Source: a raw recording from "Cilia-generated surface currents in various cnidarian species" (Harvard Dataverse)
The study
Live cnidarians of many groups were filmed after a concentrated suspension of fluorescent beads (63-75 or 1-5 µm) was applied, to trace any water movement along the body surface. There are usually three specimens or colonies per species; no treatments or controls are recorded.

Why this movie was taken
It is one raw recording in that survey, not chosen for what it shows. It films live Craterolophus convolvulus specimen #3, a stalked jellyfish (staurozoan) with clusters of knobbed tentacles, with 63-75 µm beads, in one magnified colour view under red fluorescence lighting. Beads are bright dots, clumps or clouds, and discs when out of focus; glow enlarges them. Cilia are not labelled and no tissue stain is recorded; tints depend on lighting. Other objects may be substrate, dish or tools. Orientation, µm/pixel and time of bead application are unknown. The 300 frames, 0.1001 s apart, cover 14.0 to 43.9 s of a 44 s video (one frame in 3 kept, shrunk 4.50x, gamma 0.7). Beads can also move by sinking, leftover flow or the animal's movements, and can stick in mucus; whole-view shifts and focus or brightness changes can come from the camera or operator.

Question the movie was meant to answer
Do beads on or near the animal's surface move, and if so where, in which direction, and in a way that suggests surface currents or another cause?

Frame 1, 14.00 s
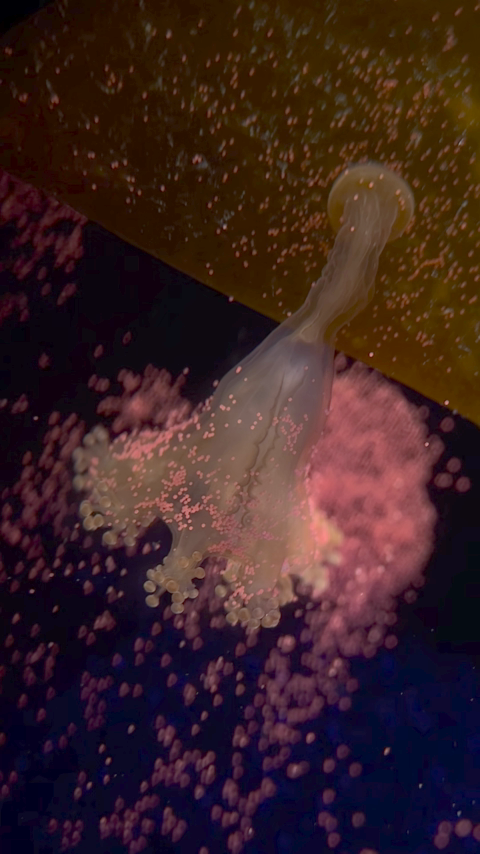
The animal is an adult stalked jellyfish, a medusozoan that lives attached rather than swimming. A pedal disc anchors it to the substrate, a slender stalk carries the funnel-shaped calyx, and the calyx margin bears arms tipped with knobbed tentacles. In staurozoans generally, these tentacles carry stinging cells and adhesive surfaces that seize small prey, while muscles bend the arms inward to bring food to the mouth inside the calyx. The dark, wavy paired lines through the translucent wall are probably edges of internal folds or gonads.

Many cnidarian epithelial cells carry a cilium. If enough of them beat together, they can drive mucus and particles across the surface, to clean it or move food. The beads test whether this epidermis does so: cilia should carry them along consistent paths over a still body, whereas muscle would move beads and tissue together.

The animal now looks relaxed, with its stalk extended and tentacle clusters open. Sharp beads lie over the outer calyx wall, densest toward the arms, while the stalk is nearly bare. They may be resting there or held in mucus. The blurred bead mass beside the calyx lies at another depth, probably settled or suspended. One frame cannot show transport.

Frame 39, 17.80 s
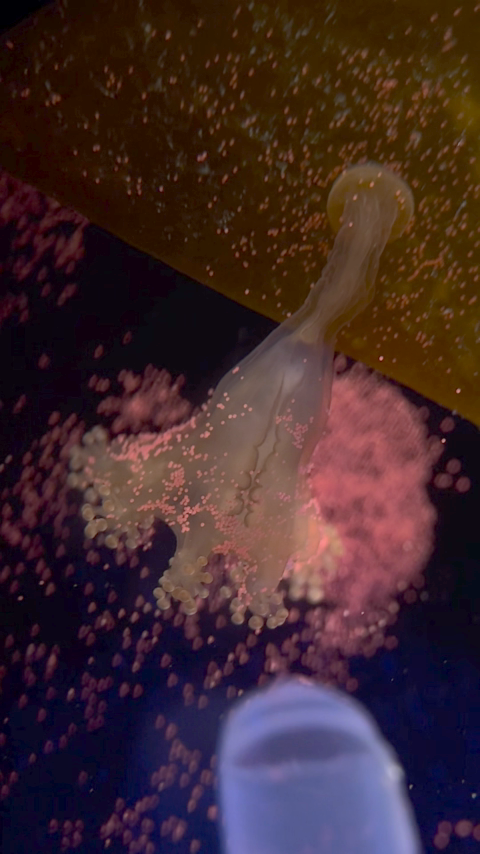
The animal makes a fast, probably muscular twitch that swings its rim toward the dense bead mass, then relaxes most of the way back. It is almost still until about 15.8 s, except that one lower arm creeps slightly outward. Between about 15.9 and 16.4 s the lower arms swing by roughly a tenth of the distance from neck to arm tips, while the neck and pedal disc stay put. Loose beads in the open water and beads lying deeper do not jump with the body, so neither a push of water nor the camera explains the swing. In this species the coronal muscle runs in eight sections between the arms, and longitudinal muscle runs in the arms [PMC5088631]; uneven contraction could tilt the rim. No trigger is visible: uneven jitter of the floor beads, probably surface ripples from the operator, begins at about 16.6 s, and the tool appears at 17.7 s. By 17.8 s the arms have largely returned, probably by muscle relaxation and recoil of the springy mesoglea, perhaps helped by those ripples. The tentacle clusters stay open.

Many surface beads ride with the wall through the twitch, as stuck or resting beads would. Before it, beads on the middle of the calyx do not measurably shift along the wall, although sharp beads in the open water beyond the arms drift stalkward by roughly 1% of the neck-to-tip length per second. This interval gives no evidence of ciliary transport, but mucus-held beads could hide it.

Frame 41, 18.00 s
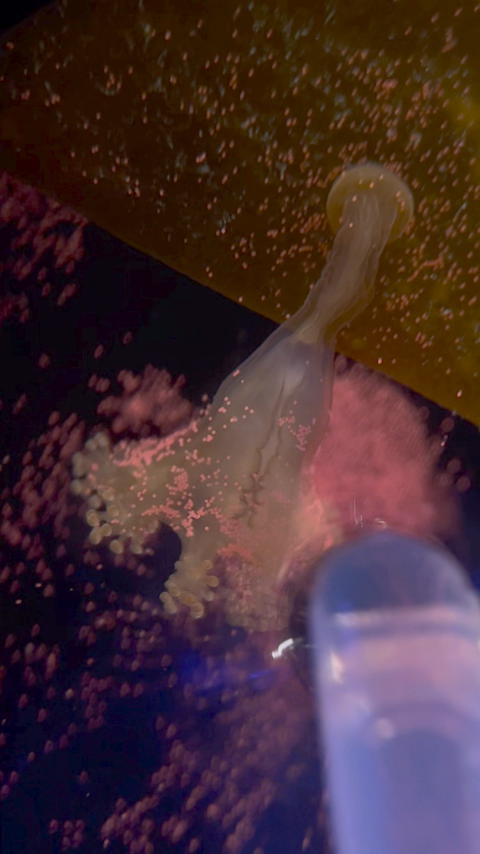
The animal has not visibly responded yet. The pedal disc stays anchored, the stalk keeps its length and bend, and the arms that remain in view are still spread with their tentacle clusters open. In cnidarians generally, a nerve net can trigger muscle contraction after touch or strong water movement, but 0.2 s may be too short to judge that here.

The tool comes over the arms and probably breaks the water surface here at 18.00 s, when glints and curved distortions first appear around it. Refraction through the rippled surface could explain the blurred nearby tentacles and beads and the slight shift of the other arms, so these are not evidence of bending or bead transport. Beads on the upper calyx keep nearly the same pattern, consistent with resting or stuck beads.

This apparent entry comes about 2 s after the earlier swing, so it cannot have caused it, which fits the reading of that swing as the animal's own twitch.

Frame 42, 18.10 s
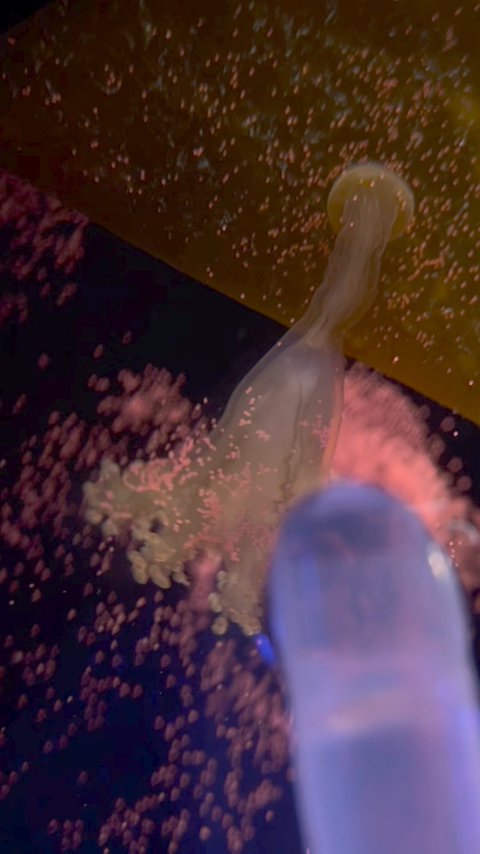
The calyx swings over its anchored base within about 0.1 s, in the same direction as the earlier twitch, toward the dense bead mass. This time the motion looks passive: the neck and the base of the calyx shift too, which they hardly did in the twitch, while the visible arms shift much farther and the pedal disc holds its place, as expected of a flexible body pivoting on its stalk. Deeper beads beyond the arms keep their places, so the camera did not cause this. Refraction may still distort the area near the tool, but it would not readily explain this graded shift.

The tool pushes farther over the arms at the same moment, so displaced water or direct contact probably moves the body. The visible tentacle clusters stay open and the arms do not fold inward, which gives no sign of muscular withdrawal. Many beads on the upper calyx travel with the wall, but some at its trailing edge are left in the water just outside it, so the sudden swing begins to shed beads; neither motion is evidence of ciliary transport.

The small arm shift attributed to refraction at 18.00 s may have been the start of this swing.

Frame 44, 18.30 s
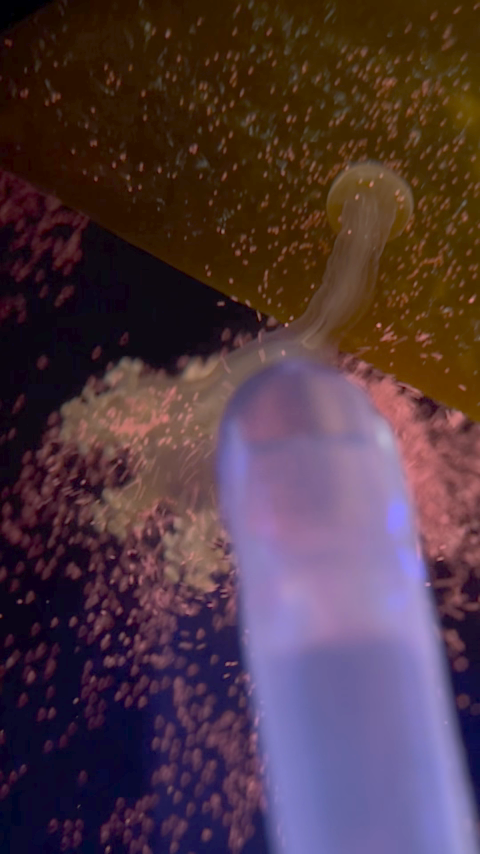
The calyx now swings the other way, away from the dense bead mass and the tool, probably because the tool pushes it directly or drives water against it. Little of this shows at 18.20 s; most of the swing comes in the next 0.1 s, as the tool advances to the base of the calyx. The pedal disc and lower stalk hold still while the body bends sharply where stalk meets calyx, suggesting this narrow region acts as a flexible hinge. Elastic recoil from the previous swing may add to the push.

The arms stay spread with tentacle clusters at their tips, so there is no clear muscular withdrawal, although the tool hides part of the calyx.

Many beads on one arm travel with it, as resting or mucus-held beads would. Others streak near the calyx and the dense mass breaks up, consistent with strong imposed flow. Any slow ciliary transport would be masked here.

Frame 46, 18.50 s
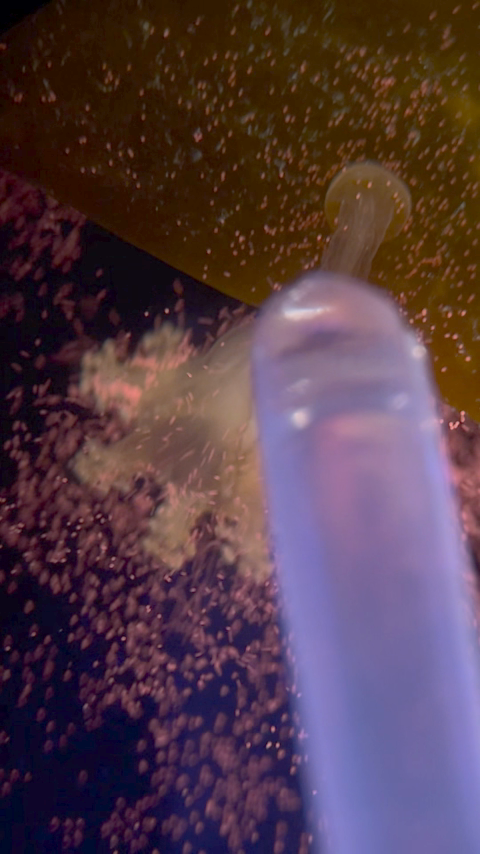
The calyx is still being pushed around passively, first a little farther from the tool and then, by 18.50 s, toward the substrate. The pedal disc stays fixed and the visible part of the stalk hardly moves, so the animal keeps its attachment while its flexible upper body yields. The tool now covers the junction of stalk and calyx, so direct pushing and water drag cannot be separated, nor can bending at the suggested hinge be followed.

The arms remain spread, and at 18.50 s the gaps between their tentacle clusters are plain. About half a second after the tool appeared to enter the water, there is still no clear muscular withdrawal.

A dense bead patch rides with one arm through both movements, so it is probably held by mucus or lodged among tentacles. Loose beads instead streak around the arms at 18.40 s, and some reach the formerly sparse water between arm and substrate. This sudden, widespread motion fits tool-driven flow, not ciliary transport.

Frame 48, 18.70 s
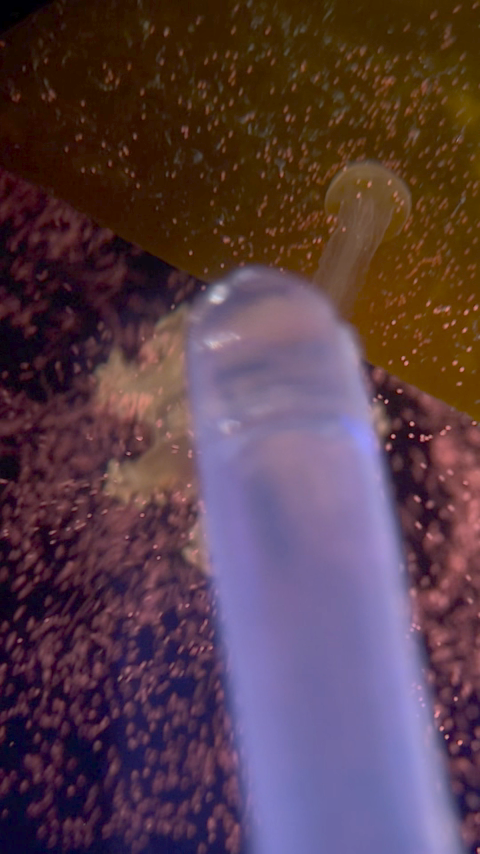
The calyx swings back toward the remains of the dense bead mass while the pedal disc keeps its grip. One lower arm starts shifting by 18.60 s, and by 18.70 s the visible arm tips have all moved that way. The tool slides in the opposite direction, so it is not simply pushing the arms ahead of it. Return flow, friction or leverage from contact, or elastic recoil of the body wall could explain the reversal. Muscular shortening remains possible, but the arms stay separate and much of the calyx is hidden, so the shift alone is not evidence of withdrawal.

The bright bead patch on the uppermost visible arm becomes less distinct at 18.70 s. Its beads may have been sheared loose, or the arm may have turned or blurred, so the attachment inferred earlier is less secure. Loose beads spread farther around the arms while most on the substrate stay put, consistent with stirring that would mask ciliary transport.

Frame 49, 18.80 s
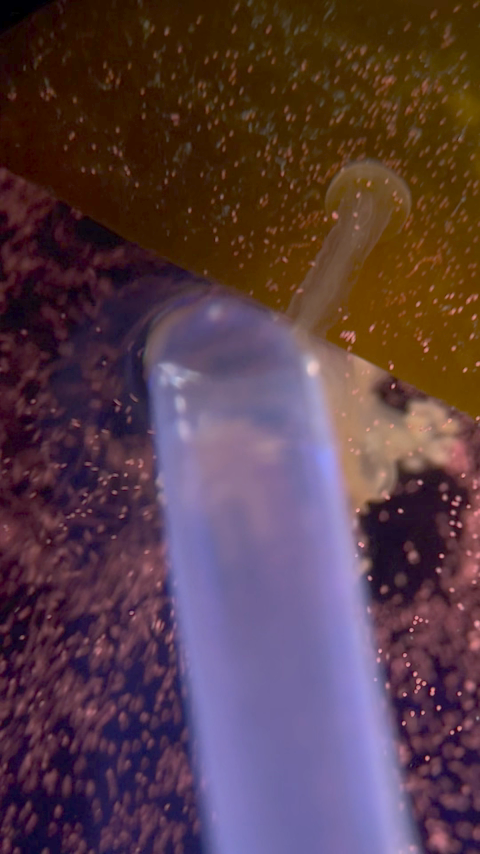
The calyx completes its reversal in a fast flip. Within 0.1 s the arms leave one side of the tool and the calyx reappears on the other, toward the remains of the dense bead mass. The pedal disc stays put, but the upper stalk tilts slightly the opposite way, following the tool. The body is now sharply angled where stalk meets calyx, which strengthens the idea of a flexible hinge there. The tool probably drags this junction sideways while contact leverage, return flow or elastic recoil rotates the calyx around it.

Tentacle clusters are still recognizable on the exposed arms, which does not suggest strong withdrawal, although much of the calyx is hidden and the clusters are hard to separate. The stalk has not shortened, but this says little: Craterolophus lacks the four longitudinal muscle bands that run through the stalk of many staurozoans [PMC5088631], so its contractions are likelier to show at the calyx and arms.

Beside the arms, a bead-poor gap opens and loose beads are redistributed. This sudden change fits water displaced by the calyx and tool, so any ciliary transport remains untestable here.

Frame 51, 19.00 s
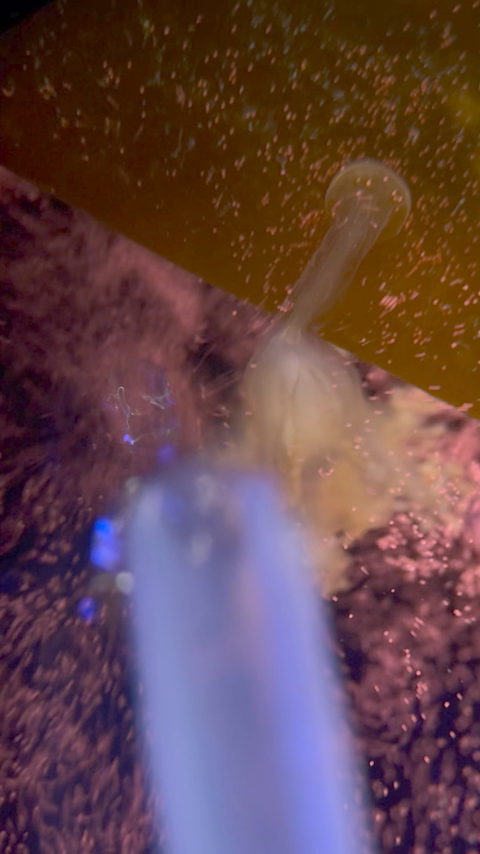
The calyx swings partly back into line with the stalk as the tool retreats, so the sharp bend at their junction relaxes. At 18.90 s the tool has drawn back only slightly; by 19.00 s it has moved well clear of the junction, exposing a funnel-shaped calyx joined to the stalk by a narrow neck. That supports the hinge suggested earlier. Release from contact, elastic recoil and water following the tool could all contribute. The pedal disc stays attached, so the animal has not been dislodged. The arms look bunched and blurred, and rapid motion or refraction through the disturbed water surface could account for this, so muscular folding cannot be judged.

Beads streak around the tool tip at 18.90 s, then a diffuse bead cloud fills the formerly bead-poor water beside the calyx. Beads also refill the gap below the arms. Such fast, widespread refilling fits water rushing in behind the tool, not ciliary transport. The tool may also have released fresh suspension: in another recording of this species, beads first appeared when a similar tool entered.

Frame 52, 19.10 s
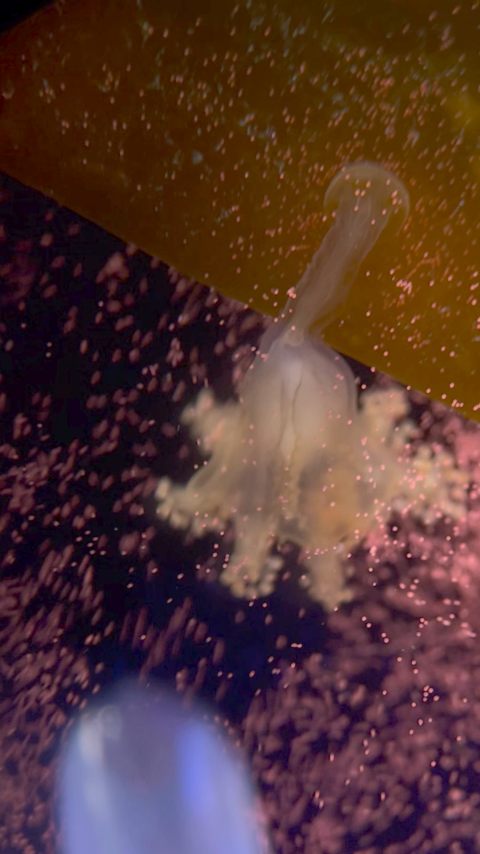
The animal has come through the stirring with its arms spread and no visible withdrawal. By 19.10 s the tool has cleared the arms, and several stand well apart around the calyx rim with knobbed tentacle clusters at their tips. The bunched look at 19.00 s was therefore probably mostly blur and refraction, since such quick muscular re-spreading is less likely. The calyx lies nearly in line with the stalk, consistent with elastic mesoglea restoring its posture once released, perhaps helped by water following the tool. The pedal disc and stalk length are unchanged, so attachment held for the 1.1 s since the tool's apparent entry.

Many blurred beads streak roughly along the tool's line of retreat, even far from the animal, as expected of a wake. Sharp beads in the open gap streak much less, so flow probably differs with depth. Their presence there also means that sharp focus alone does not show that beads over the calyx touch it. Ciliary transport still cannot be tested.

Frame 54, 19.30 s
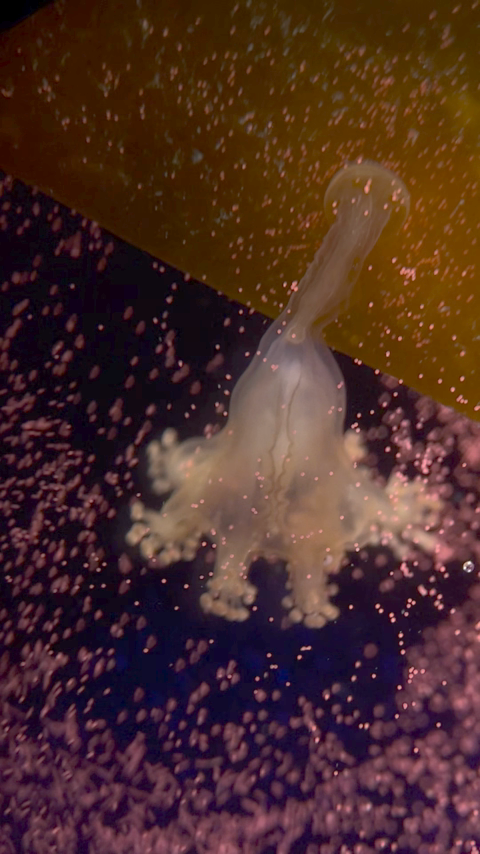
The calyx keeps swinging over its anchored pedal disc after the tool has gone, moving away from the dense bead mass as its arms carry farther out. Since the tool leaves view by 19.20 s, the motion probably comes from leftover flow and the body's own momentum and elasticity. The neck stays nearly fixed, again acting as the pivot. Tentacle clusters remain open and distinct, so there is still no visible muscular withdrawal. The calyx and arms look slightly extended, but tilting into the plane of view could explain that as well as muscle relaxation.

The calyx now carries far fewer sharp beads than before the tool. Several over a lower arm do not follow it: the arm slides sideways beneath them, leaving one that lay over its tip just outside it. These beads probably float above the animal, unlike the many that rode with its wall before the stirring, most of which have been swept off or scattered. Blurred beads streak less near the arms but curve in varied directions farther out, fitting decaying eddies rather than ciliary transport.

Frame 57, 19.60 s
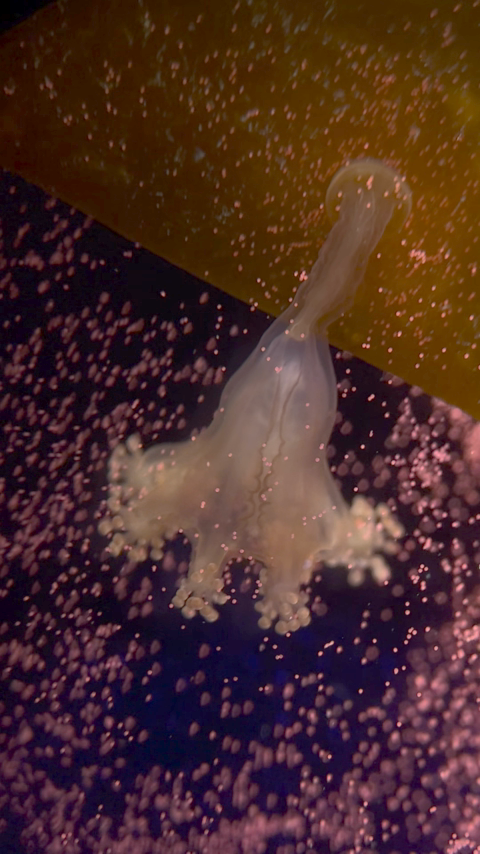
The calyx keeps swinging away from the dense bead mass, but the swing is dying down: the lower arms shift by less in each successive step, while the pedal disc and neck barely move. This fits a flexible body giving up momentum to viscous drag as the wake weakens, not a muscular bend. The tentacle clusters stay open and the stalk keeps its length. A cluster beside the calyx, on the side of the bead mass, slips from view behind the wall, so the calyx is probably also twisting slightly.

Sharp beads over the calyx now separate clearly from the tissue. A short row near the arm bases drifts toward the stalk and slightly toward the bead mass while the wall's paired lines move the other way. A pale spot at one arm base, by contrast, travels with the arm. Sharp beads over nearby open water also drift stalkward, so the row is probably carried by leftover flow above the animal, although ciliary transport at the surface cannot be excluded.

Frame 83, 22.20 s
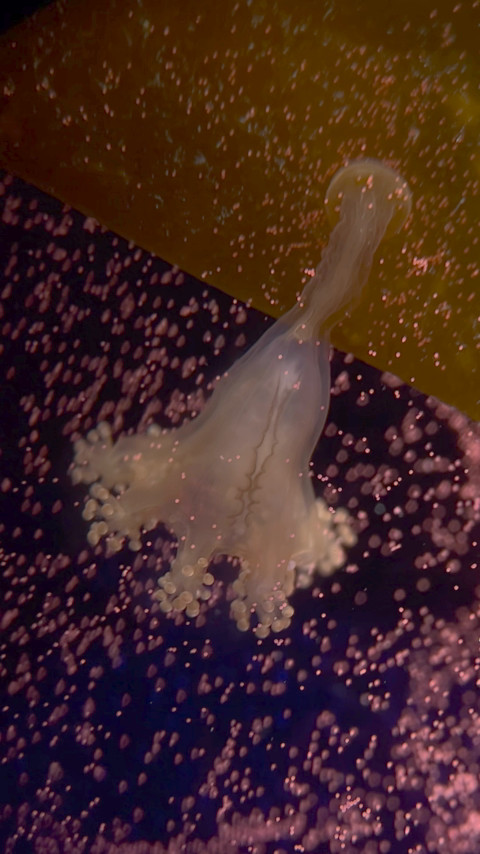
The calyx is settling back close to the lean it had before the stirring as the wake dies down. Most of its remaining swing away from the dense bead mass comes before about 20.5 s, then slows to a creep, while the pedal disc and neck stay put. This fits viscous drag and elastic recoil of the mesoglea, although weak muscle tone could contribute to the late creep.

The arm cluster nearest the bead mass draws in against the calyx wall, while two clusters separate more clearly on the opposite side, strengthening the suggestion of a slight twist. The tentacles on the other arms stay open, so there is no general withdrawal about 3 s after the tool left.

Bead motion is slower but still uneven: beside the near arm, one blurred particle almost stands still while a neighbouring group drifts away from the animal. Such differences suggest residual flow varying with position or depth. Several sharp beads now overlie one lower tentacle cluster, but contact or capture cannot be confirmed, and no consistent ciliary stream is visible.

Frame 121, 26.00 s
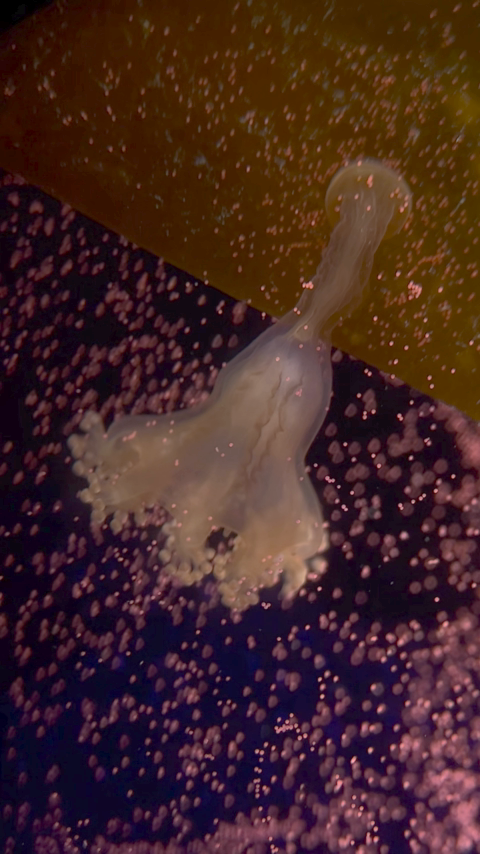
The animal probably makes another active movement here, partly drawing in its calyx rim and arms. The calyx first leans toward the dense bead mass, peaking at about 23.8 s, then swings back past its starting position by about 25.4 s. The lean on the far arms is about as large as in the twitch near 16 s but takes most of a second to build. The lower arms shorten mainly by 24.1 s, a little more until about 25.4 s, and then hold. The gap between two arms narrows, and the cluster nearest the bead mass folds inward. The pedal disc and stalk barely change, so the response is local to the calyx, where this species has coronal and longitudinal muscles [PMC5088631]. Tilt or twist may contribute, yet several arms drawing in while the wake fades favours contraction. It might be a delayed response to touch, stirring or beads, or spontaneous; the frames cannot tell. The inward draw at 22.20 s may have been its start.

Sharp beads below the arms, including small clumps, drift steadily stalkward, even while the arms hold, whereas many blurred beads beneath barely move. They probably float in a shallow layer, perhaps at the water surface, so this coherent drift is not good evidence of ciliary transport.

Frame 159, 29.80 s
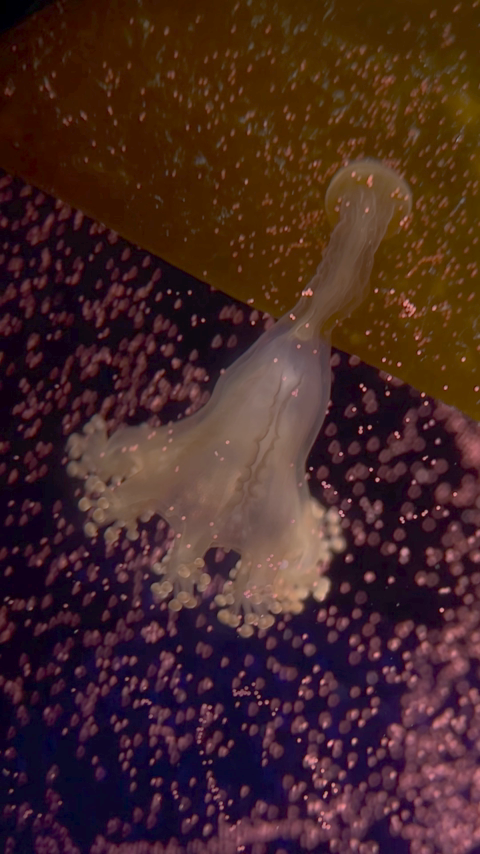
The animal reverses the partial withdrawal and reopens its arms. From about 26.6 s the lower arms push outward, fastest before about 28 s and then more slowly. Bunched knobs separate until thin tentacle stalks show between them, and the cluster nearest the dense bead mass unfolds beyond the calyx wall. The pedal disc and stalk barely change, so this remains local to the rim. Such gradual reopening at several arms supports the earlier reading as muscle contraction; probably the muscles relax while elastic mesoglea and internal fluid pressure re-extend the tissue. Spreading the knobs would restore their reach for prey.

Sharp bead clumps below the arms still drift stalkward and about equally away from the bead mass, largely keeping their shape but slowing by nearly half between about 26 and 30 s. This fits floating rafts in fading residual flow. Beads beside one lower arm's tip now overlie its cluster as the tentacles extend past them; they are not carried outward with the tips, so capture is not shown, nor is a ciliary stream.

